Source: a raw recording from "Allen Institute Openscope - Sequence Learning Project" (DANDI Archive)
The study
Head-fixed mice on a running wheel passively watch three 2 s greyscale natural movie clips (A, B, C) while two-photon microscopy images four visual cortical areas at two depths each. Random-order sessions come before and after training on the fixed sequence A-B-C. The study asks whether cortical neurons come to predict a learned sequence, and whether several areas share this.

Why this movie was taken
It is one of many recordings, not chosen for its content; a random-order session with no earlier training on record. Awake male mouse 695164, 136 days old, Cux2-CreERT2;Camk2a-tTA;Ai93; V1, 251 µm deep, 63 min into the session. GCaMP6f in upper-layer excitatory neurons brightens when a cell fires. Left: fluorescence. Right: same field as dF/F against each pixel's median in this clip, 0% black to +98% white; flickering speckle is noise. 142 frames over 59.32 s (about 0.42 s apart, 4 raw frames averaged), 1.2 µm pixels, smoothed, motion-corrected. Brief events are blurred. Onsets (s): C -1.3, 0.8, 2.8, 10.8, 14.8, 20.8, 28.8, 32.8, 38.8, 44.8, 48.8; A 8.8, 12.8, 18.8, 22.8, 26.8, 34.8, 42.8, 50.8, 52.8, 54.8; B 4.8, 16.8, 24.8, 30.8, 40.8; grey 6.8, 36.8, 46.8, 56.8, 58.8. Recorded running speed: 0 throughout.

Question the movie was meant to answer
Which V1 cells change brightness, when, and does this relate to the clips or grey screen?

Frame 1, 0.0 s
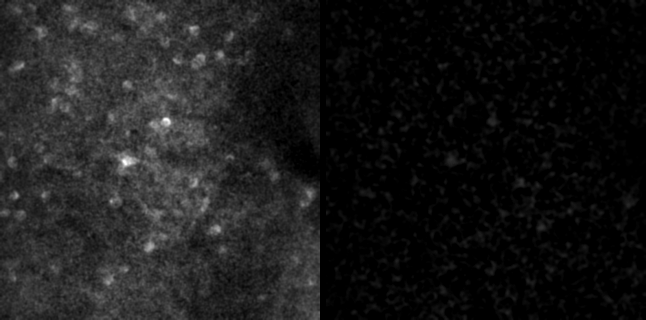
The layer 2/3 excitatory neurons of V1 are mostly near baseline, 1.3 s into clip C, with at most a few slightly active. These pyramidal cells receive visual drive from the thalamus via layer 4, along with input from neighbouring and higher areas, while local inhibition, probably important here, keeps their firing sparse. When a cell spikes, calcium enters through voltage-gated channels and binds GCaMP6f, which brightens quickly and fades over several hundred milliseconds, so each frame reports recent spiking rather than single spikes.

Scattered somata stand out from a diffuse haze of dendrites, axons and out-of-focus cells; some look ring-like, as expected when the indicator is excluded from the nucleus. The dark area at one edge is probably the shadow of an overlying blood vessel, so activity there would be missed. The two brightest somata near the centre, and a dimmer one beyond them, coincide with faint dF/F patches, suggesting calcium modestly above their medians. Resting brightness alone also reflects indicator level, so it does not show firing.

With the mouse stationary, running cannot explain changes. Repeated clips in random order test whether cells prefer particular content or grey; without a learned sequence, this session provides a baseline for later prediction.

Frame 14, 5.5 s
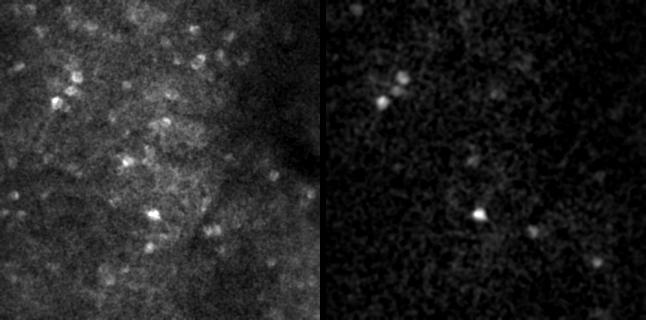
A sparse group of layer 2/3 neurons fires within about 0.7 s of the switch to clip B, after two repeats of clip C evoked no comparable response. One soma below the centre brightens most, three neighbouring somata near the opposite edge rise together, a few scattered cells rise weakly and the neuropil lifts across the field; most other somata stay near baseline. Features in B's opening frames probably match these cells' receptive fields, so thalamic and recurrent excitation exceeds local inhibition. Adaptation to C may also have helped, since a new image can drive less fatigued inputs.

The strongest cell had flickered faintly at 4.2 to 4.6 s, late in C, but was back at baseline 0.2 s into B, so its strong burst began during B and the earlier flicker was a separate, weaker event. One of the trio flickered faintly at 3.8 s, also during C, so neither cell is strictly exclusive to B. The trio's shared timing could reflect common input rather than mutual connections. Later B presentations will test whether this is selectivity or chance firing.

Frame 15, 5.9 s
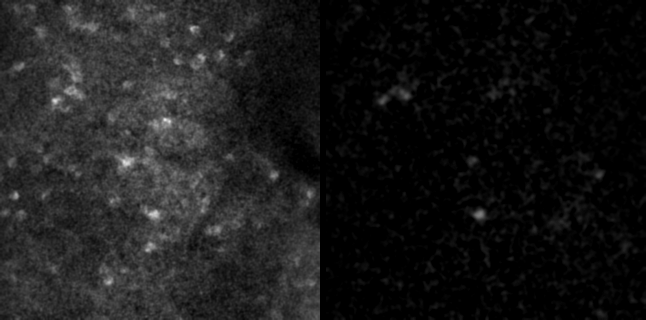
The layer 2/3 response to clip B is already waning about 1.1 s into the clip, with some 0.9 s still to run, so these neurons probably responded to its early content rather than firing throughout. The strongest soma has lost a little over half its dF/F but remains the brightest. All three cells of the trio fall together, to between about a fifth and a third of their values 0.4 s earlier, which fits one shared burst of drive that has ended. The two weak responders beyond the strongest cell have also faded.

A drop this fast fits calcium being pumped out and unbinding from GCaMP6f once spiking slows or stops; residual brightness may be leftover calcium or a few further spikes. The drive could have ended because the scene moved on, or because of adaptation or recruited inhibition. A faint soma near the centre falls more slowly, and no new strong responder appears.

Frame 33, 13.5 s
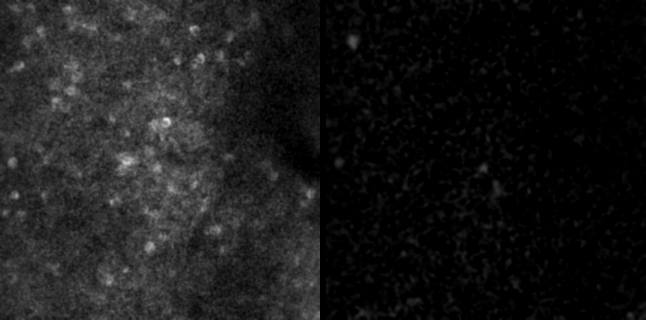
The B-responsive cells are back near baseline by 7.2 s, and layer 2/3 activity then passes through different single cells rather than one recurring group. One soma near the far end brightens 0.4 s into grey and peaks at 0.8 s, perhaps responding to B's disappearance; its continued climb makes leftover calcium from B an unlikely full explanation. Late in grey (8.0 to 8.4 s) no cell stands out and the diffuse signal is weakest, consistent with less visual drive to the neuropil.

Clip A evokes no clear soma at 0.9 s, but at 1.3 s (10.1 s) a central soma and several scattered cells rise moderately. A cell beside the central one then fires strongly at 1.7 s (10.5 s) and is already fading when C begins, so its burst belongs to late A. The grey-active cell is faintly bright at 10.9 s, only slightly weakening a grey preference.

Now, 0.7 s into A's second showing, one outlying cell rises weakly after a brief central flash at 13.0 s. Their absence at a similar phase of the first A suggests variable responses or spontaneous firing.

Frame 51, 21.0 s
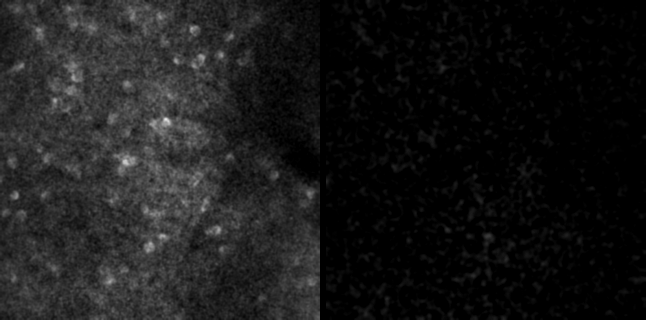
Layer 2/3 keeps firing sparsely, mostly one cell at a time. An edge cell fires at 13.9 s, 1.1 s into A. At 14.7 s, 1.9 s into A, another edge soma brightens far more than any other, while two cells rise weakly; by 15.1 s it has largely faded, which fits a short spike burst followed by calcium clearance. It had flickered faintly at a similar phase of the first A (10.5 s), when a different cell was strong, so a late-A drive of variable strength is possible, but now, 0.2 s after the third A ended, it is dark.

The interval's broadest rise comes at 16.4 s, 1.6 s into C, when a neuron next to the earlier B trio fires strongly and the neuropil lifts over most of the field for a single frame.

B's return evokes no clear soma at 0.4 s (17.2 s), only a slight, broad rise. Two scattered cells rise at 1.3 s, and a bright soma below the centre rises weakly at 1.7 s (18.5 s). It is not the earlier strongest B cell, which stays dark, so that response did not recur; brain state or eye position may have changed its drive.

Mid-A is quiet at 19.8 s, as in the first A, apart from one cell near the trio at 20.2 s. C has only just begun.

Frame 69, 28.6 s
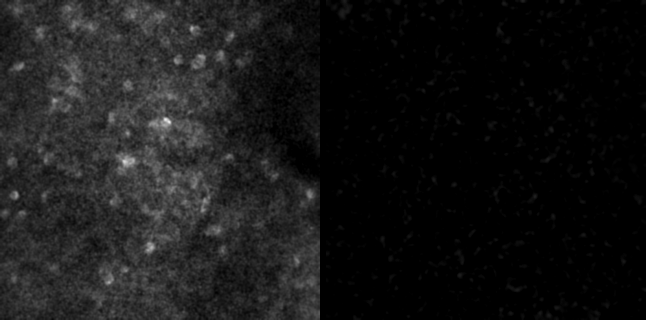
Layer 2/3 keeps passing activity through brief, separate single-cell bursts and falls quiet late in clip A. At 22.3 s, 1.5 s into C, one soma near the field's edge fires strongly and two distant ones moderately; all three are dim by 23.6 s. An edge cell that fired 1.1 s into the second A is bright again 0.8 s into this A, but its calcium had begun rising about when C gave way to A. By 24.8 s it too has dimmed, consistent with a short burst followed by calcium clearance.

B's third showing brings a moderate burst in one lower soma within 0.4 s (25.2 s), then only weak rises at 1.3 s (26.1 s), including another edge cell. None is the strongest cell of the first B showing. In the next A, a soma on the opposite side fires at 0.5 s (27.3 s), while the previous A's cell is dark, so neither looks like a fixed A response, though the phases differ slightly.

Now, 1.8 s into A, no soma stands out and the diffuse signal is low, as it was at 24.8 s. Late A may drive the neuropil weakly, or network state may have dipped twice by chance; late firing in earlier A showings suggests the single-cell responses vary.

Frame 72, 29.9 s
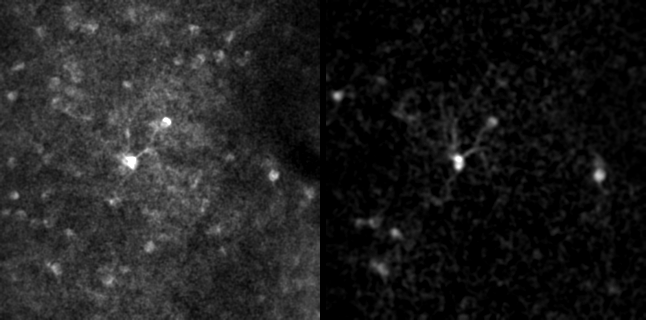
Layer 2/3 leaves its quiet spell about half a second into clip C, and by 1.1 s one neuron near the centre fires strongly enough for its dendrites to light up. The population is still quiet 0.2 s into C. At 0.6 s the neuropil rises broadly and a few somata brighten weakly, most of which then fade as a different set takes over: the central neuron, a strong cell beside the vessel shadow and several weaker cells.

Calcium in both soma and processes suggests a spike burst, with backpropagating action potentials probably opening dendritic calcium channels; local dendritic spikes could contribute. One process seems to reach the bright neighbouring soma, which was already rising at 0.6 s, but crossing or overlap does not show a synapse. The two-lobed soma may be two adjacent cells.

The broad rise fits renewed visual drive, yet a shift in arousal could do the same. No comparable response appeared in the first C showings, so a fixed preference for C is unlikely.

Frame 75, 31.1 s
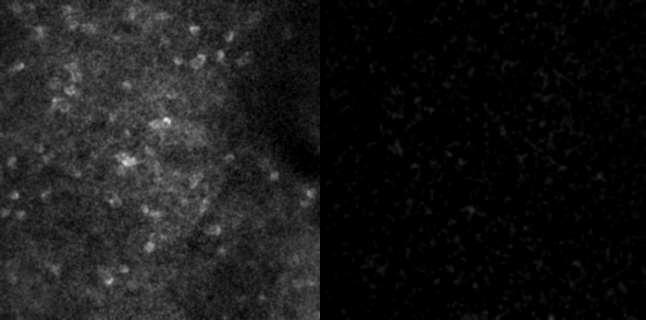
The layer 2/3 burst ends within about half a second while clip C is still playing, and firing passes briefly to another cell before the field goes quiet. By 1.5 s into C the central neuron has lost about two thirds of its signal and its dendrites have vanished, while the cell beside the vessel shadow dims more slowly, perhaps from later spiking. Calcium clears quickly from thin dendrites, so a stopped burst can explain this. Resting somata keep the same contrast from the burst to the quiet, so a focus shift is not needed to account for either.

Just before C ends (30.7 s), a soma below the central neuron brightens, with a faint process nearby, and is back near baseline 0.4 s later. Now, 0.3 s into B, no soma stands out and the neuropil is low. Visual drive may not yet have raised calcium detectably, so this does not show that B is ineffective.

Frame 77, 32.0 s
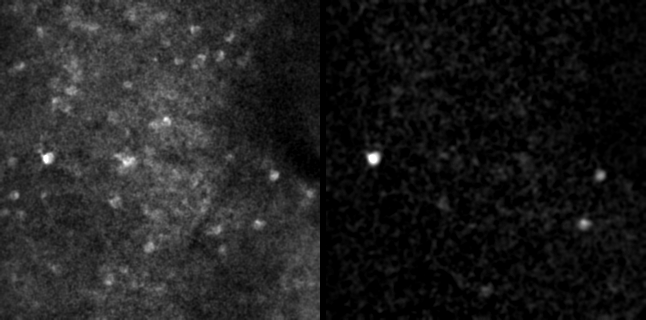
Clip B now engages a sparse, widely separated set of layer 2/3 neurons, so the quiet at 0.3 s reflected early timing rather than a lack of drive. By 0.8 s into B, a soma near the field's edge and one beside the vessel shadow have risen together, with two weaker patches around the central bright soma. By 1.2 s the central patches have faded, the edge cell has surged to the strongest signal in the field, the vessel-side cell persists, and a neighbour below it joins.

GCaMP6f rises faster than this climb, so the edge cell probably kept spiking or fired a second burst, although averaging could have diluted a late onset. Its surge is confined to the soma while nearby resting cells barely change, so a focus shift is unlikely.

The neuropil also lifts slightly, consistent with renewed visual input. The staggered timing suggests cells tuned to different moments of B, but the weak earlier B showings argue for caution, and spontaneous firing remains possible.

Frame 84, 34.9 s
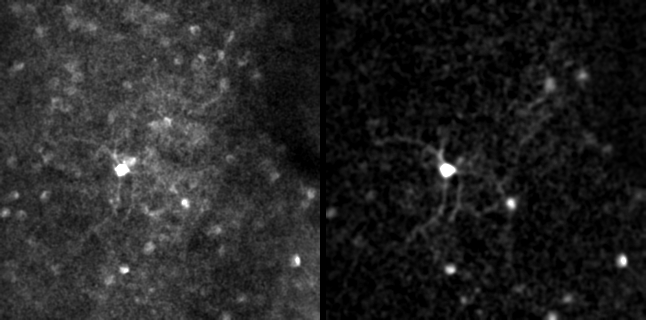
Layer 2/3 firing hands over from the B-driven edge cell to a tight cluster of central neurons during clip C, then flares across scattered cells at the C-to-A switch. The edge cell stays strong to 1.6 s into B while its vessel-side partners fade, suggesting prolonged spiking, and is faint 0.9 s into C. The field is darkest right at C's onset.

The central neuron that fired in the previous C rises by 0.9 s into this one and peaks at 1.3 s with a lit dendrite, essentially the same phase as before. At 1.7 s it has dimmed and a touching neighbour matches it, while a neuron at the opposite edge from the B-driven cell switches on. The neighbour on the other side, which rose only moderately at 1.3 s, then fires hardest, its soma saturating and dendrites glowing in several directions, probably through backpropagating spikes. Adjacent cells thus fire at different moments despite probably sharing inputs.

Since A began only 0.1 s ago, and the edge neuron started before it, late C is the likelier driver, though the switch or spontaneous synchrony could contribute. The same neuron firing about 1.2 s into C twice running strengthens a possible C preference that I had called unlikely, at least in the network's present state.

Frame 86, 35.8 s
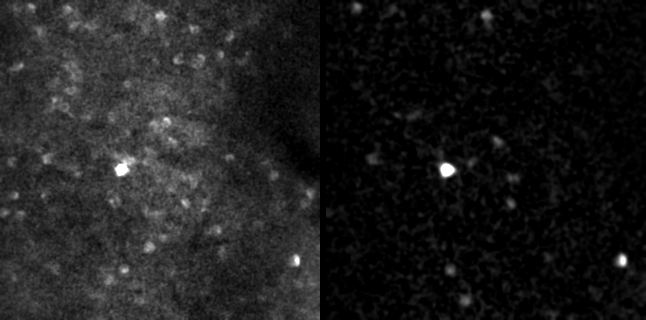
The flare of layer 2/3 firing at the C-to-A switch fades as clip A continues, leaving two neurons strongly active. The central neuron's dendrites weaken within 0.4 s and are almost gone by 1.0 s into A, while its soma stays saturated. Thin dendrites clear calcium faster than the soma, so the burst has probably slowed or ended, but saturation hides any somatic decline and some spiking could continue. Resting tissue keeps its texture, so loss of focus is unlikely to have hidden the dendrites.

The edge neuron that began in late C brightens further to a peak 0.5 s into A, which suggests fresh spiking. It also fired 0.5 s into the previous A (27.3 s), so A's opening may drive it in addition to late C. A neuron at the far corner fires briefly at the same moment. A neuron to the right of the central one drops from strong to weak, and the two distant cells beyond it disappear.

By 1.0 s A has recruited only a few weak replacements and the neuropil has fallen. Most of the flare therefore came from late C, the switch or a brief network event, with a small contribution from early A.

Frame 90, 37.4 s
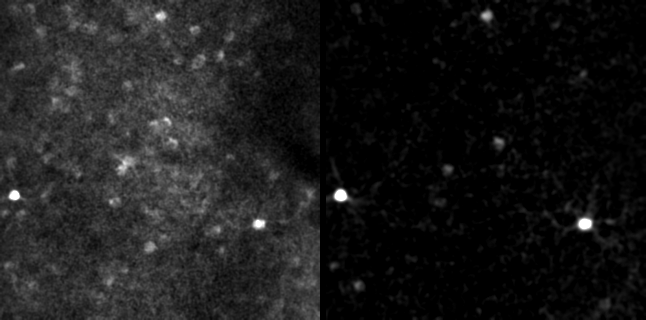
Layer 2/3 passes activity from a late-A group to two widely separated neurons as the screen turns grey. At 1.4 s into A, two somata above the central neuron, two weaker ones beside it and one on its opposite flank brighten together, one with a lit process. They dim by 1.8 s, so A does recruit replacements, only later than my last note implied. One of the weaker pair also fired late in the first A (10.5 s), so it may respond to that part of the clip. The central soma, no longer saturated, declines smoothly over more than a second, as calcium clearance after a burst would predict.

Two distant cells brighten by 0.2 s into grey and saturate by 0.6 s, with dendrites visible on both. Their calcium probably climbs through continued spiking, with backpropagating spikes carrying it into the dendrites. The timing fits a response to A's disappearance or to the luminance change, but late-A drive blurred by averaging or spontaneous bursts could also explain it. The next grey at 46.8 s can test this. Most other cells fall quiet, consistent with weaker visual input.

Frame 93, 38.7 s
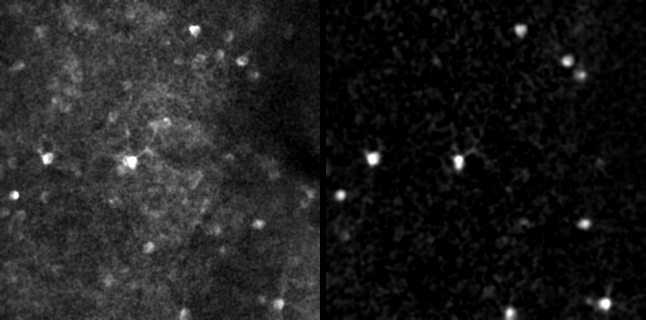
Layer 2/3 becomes more active during grey, recruiting a succession of scattered neurons without any clip on screen. A neuron at the far side from the bottom group fires by 1.1 s into grey, with a lit process, and is dimming by 1.9 s. Two neighbours beside the vessel shadow and a cell near the opposite corner are bright by 1.5 s. Then a central soma, a cell to its left and one at the near edge surge by 1.9 s.

The central cell's dendrites light up, probably through backpropagating spikes, while its touching neighbour, left over from the earlier burst, fades. The two saturated cells decline at different rates, so the slower one may have spiked longer.

These rises began before C (38.8 s), so C cannot have started them. Internally generated activity, an arousal shift or eye movement is likelier; anticipation is untested. Late grey was quiet at 8.4 s, so grey has no fixed effect, and my link between quieting and weak visual input was premature.

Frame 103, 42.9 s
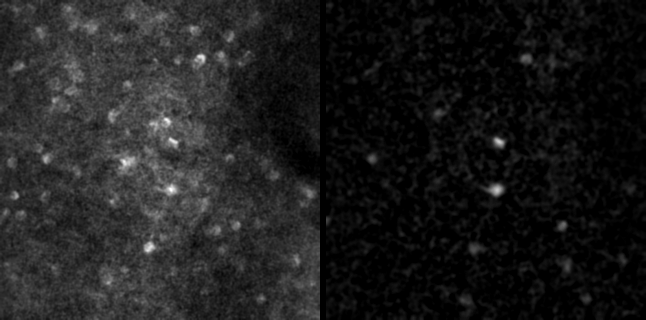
Layer 2/3 carries its late-grey firing into clip C, then thins to a few cells as B plays. The neuron left of centre, already saturated in the last moments of grey, stays saturated to 1.6 s into C. It dims at the C-to-B switch, saturates again 0.9 s into B and is faint when A starts. This looks like at least two bouts of spiking, spanning grey, C and B, so the cell shows no exclusive preference for one clip.

The vessel-side pair, a cell above them and the central neuron fade together by 0.7 s into C, then return together at 1.2 s. Other cells stay bright through the dip and resting tissue looks unchanged, so shared input explains it better than a focus shift. The central neuron's return at 1.2 s matches its phase in the two previous C showings, which adds support for a C preference even though it also fires in grey.

Two lower cells are bright at B's onset, too early to be B-driven, and fade. One of them is the edge neuron that also switched on at the end of the previous C. Another cell is active by 0.9 s into B, joined by an edge cell at 1.3 s. Two central somata rise at 1.7 s into B and are bright now, 0.1 s into A, so late B probably drove them.

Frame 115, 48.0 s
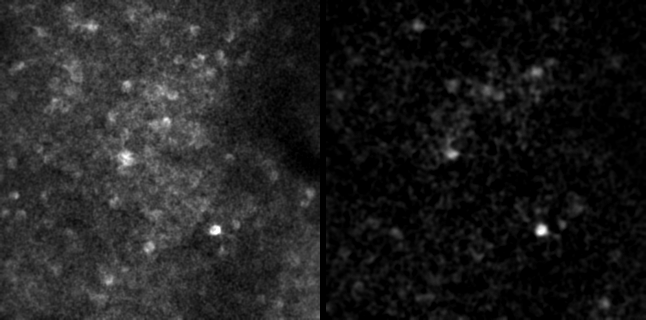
Layer 2/3 responds briefly to clip A, fires briefly in C, then becomes more active in grey. At 0.5 s into A an upper neuron saturates for about one frame and the edge neuron fires again, as it did 0.5 s into the two previous A showings. The two central somata fade by 1.0 s, supporting late-B drive with calcium clearing afterward, and by 1.8 s the field is nearly silent. Late A was also quiet in several earlier showings, so late-A drive looks weak, though not for every cell or repeat. The lower central soma fires again 0.6 s into C with a lit process, so it is not exclusive to B, and is nearly dark by 1.5 s. The edge neuron then peaks in the last moments of C, for the third C showing in a row, and is already fading 0.3 s into grey. It therefore seems tuned to the end of C and the opening of A.

Grey does not bring the earlier saturated pair. A fixed response to any clip's offset is therefore less likely, though this grey followed C rather than A. By 1.2 s, one lower soma fires hardest, with weaker cells and neuropil above, probably internally driven. Resting tissue keeps its texture, so movement is unlikely to explain the broader rise.

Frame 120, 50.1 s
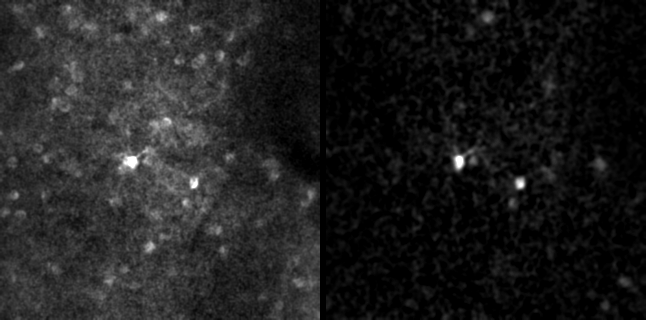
Layer 2/3 falls silent as grey ends, then clip C brings a staggered sequence of firing in nearby central neurons. The lower grey-active soma dims by 1.6 s into grey as a cell far above it, active 0.9 s earlier, brightens again briefly, and both are near baseline at C's onset. This late-grey quiet, unlike the second grey, shows that grey alone does not fix the level of activity.

A soma below the centre rises faintly at 0.4 s into C, strengthens by 0.8 s and fades by 1.3 s, when a close neighbour, barely active before, surges. The familiar central neuron jumps to saturation at the same moment with dendrites lit, probably by a burst of backpropagating spikes. These cells may be tuned to successive parts of C, but local recurrent input could also stagger them.

It is the same central neuron that fired 1.1 to 1.3 s into C at 29.9, 34.1 and 40.0 s, so it has now answered that moment in four of the last five C showings. This is good evidence that this part of C drives it. It was silent then in the first five showings, so brain state or eye position may gate the response.

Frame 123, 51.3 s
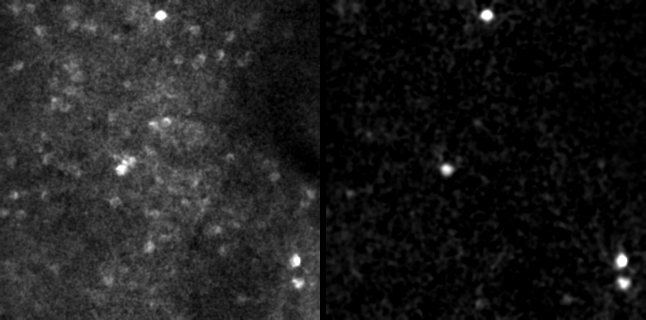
Layer 2/3 firing passes from the central neurons to new ones across the C-to-A switch, replaying the sequence seen at the earlier C-to-A switch (33.7 to 35.3 s) in the same cells. The central neuron loses its bright dendrites by 1.7 s into C, when its neighbour to the right matches its dimmed soma. The edge neuron switches on at that moment and saturates 0.1 s into A, so its firing began before A could drive it. The cluster neuron on the left surges last, 0.5 s into A, whereas before it saturated 0.1 s into A. Two appearances in this order are hard to put down to chance, and late C followed by early A probably drives it, with recurrent connections perhaps helping.

By 0.5 s into A the edge neuron is still saturated, as expected from its firing at this phase of recent A showings, and the cell just below it has joined.

The neuron at the far top rises in late C, nearly fades, then saturates in A, indicating two spiking bouts and no exclusive clip preference. Most other cells stay quiet, so excitation remains sparse.

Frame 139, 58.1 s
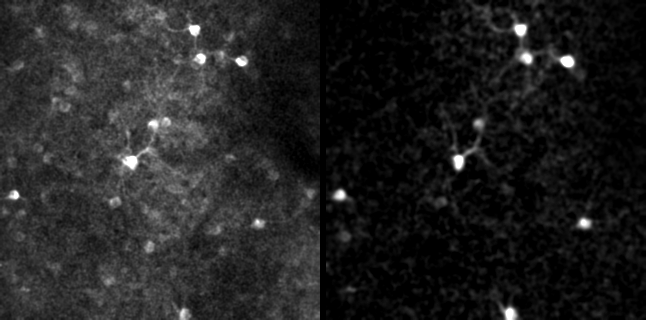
Layer 2/3 stays sparse through three consecutive showings of clip A, then fires strongly across scattered neurons in grey. The left cluster neuron saturates with glowing dendrites by 0.9 s into the first A and declines slowly into the second. The edge pair fades by the end of the first A but returns moderately 0.6 s into the second, and the edge neuron fires once more at 0.7 s into the third. It has now fired at about this phase in six A showings running, which is strong evidence for drive by A's opening.

A central soma fires from late in the first A into the start of the second, saturates late in the second and rises again late in the third and in grey. A lower neighbour peaks just after the second A ends and again as the third ends. This suggests tuning to late A or the switch, so my idea of generally weak late-A drive was too broad.

The field is nearly silent 0.4 s into grey. By 1.3 s three upper neurons, the central neuron and several distant cells are bright, some with lit dendrites, probably from backpropagating spikes. All but one of these strong cells also fired together in the second grey. That grey too followed A, while the greys after B and C did not recruit the group, so a delayed response to A's disappearance is possible, though a recurring internal ensemble remains plausible.

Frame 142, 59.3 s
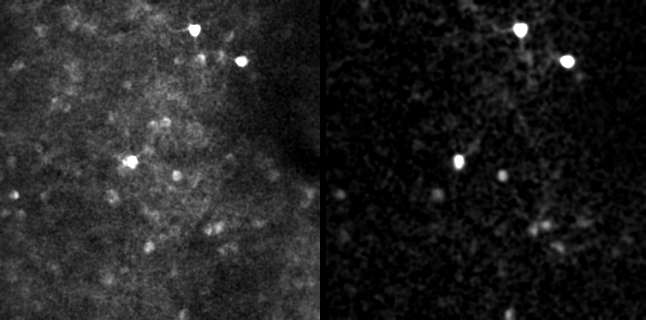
The layer 2/3 grey-screen burst breaks up as grey continues, leaving three strongly active neurons while a few others join. The middle of the three upper neurons, the distant left and right cells and the one at the near edge fall to weaker levels by 59.3 s, consistent with calcium clearance after spiking slows. The other two upper neurons stay saturated, probably through further spikes. The central neuron also stays saturated, but its dendrites, most extensive at 58.5 s, have nearly vanished, so its burst has probably slowed while saturation hides any somatic decline.

A neuron beside it appears at 58.9 s and strengthens, joined by weaker cells farther down. The second grey period began at 58.8 s without changing the screen, so their recruitment favours internal activity, an arousal shift or eye movement over a fresh visual response. The earlier burst could still be a delayed response to A's offset. Across this clip, repeats of the same random-order stimulus resemble each other more than different stimuli do, well beyond chance, so part of this firing is visually driven. The clearest cases are the central neuron about 1.2 s into C and the edge neuron at the end of C and the opening of A, both mainly in the second half.

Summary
Layer 2/3 pyramidal neurons of V1 combine visual and recurrent excitation under inhibition that keeps firing sparse. Spikes admit calcium, which GCaMP6f reports as a fast rise and slower fade. For the first 29 s, bursts were mostly brief and confined to single cells. A small group rose 0.7 s into clip B (5.5 s) and waned within half a second, and late clip A at 28.6 s was nearly silent.

From 29.9 s, bursts were about four times as frequent, often stronger, and some lit dendrites, probably through backpropagating spikes. B engaged separated cells at 32.0 s. Touching central neurons fired in succession in late C, followed by scattered cells around the C-to-A switch (34.9 s), and the same sequence returned at 50.1 to 51.7 s. Grey recruited scattered neurons by 38.7 s, one lower soma most strongly at 48.0 s, and at 58.1 s largely the group seen in the second grey. Between these episodes the population fell nearly silent, as in late A near 44.6 s. At 59.3 s two upper neurons and a central one remained saturated.

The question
The movie answers this in part, and positively. It shows which cells brightened and when, and repeats of the same randomly ordered stimulus gave more similar cell activity than different stimuli, well beyond chance, so some firing was driven by the clips. Two neurons are clearest. A central one fired 1.1 to 1.3 s into C in four of the last five showings (29.9, 34.1, 40.0, 50.1 s). An edge one fired at the end of each of the last four C showings and about 0.5 s into each of the last six A showings. Neither did so earlier, so state or eye position may gate them. The central neuron also fired in grey, so clip preference is not exclusive. The strong B responses (5.5, 32.0 s) used different cells. The two greys after A (38.7, 58.1 s) shared a group of cells that the greys after B and C did not recruit. Running was zero, so it cannot explain these changes; resting tissue texture stayed steady, so focus shifts are unlikely to. Arousal and eye movement were not measured.

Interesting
1. Bursts became more frequent and stronger, with visible dendrites, after about 29 s (21 burst onsets before, 88 after). Arousal or network excitability could have changed. I am confident of the change but unsure of its cause. Pupil recording would help.

2. Touching central neurons fired at different moments in late C, in the same order, at both 33.7 to 34.9 s and 49.6 to 51.7 s, with an edge neuron joining at the same phase. They could have different receptive fields or recruit one another. I am confident of the order and the cell identities, less of the mechanism. Receptive-field mapping and single-cell optogenetic stimulation could test this.

3. At least six neurons fired together in the two greys that followed A, 1 to 2 s after its offset. This could be a delayed offset response or a recurring internal ensemble; groups of visual cortex neurons are known to be coactive both spontaneously and during stimulation [PMC8376248]. Two occurrences cannot decide, and some of these cells also fired together during C at 40.0 s. Many greys after each clip, with eye tracking, would.

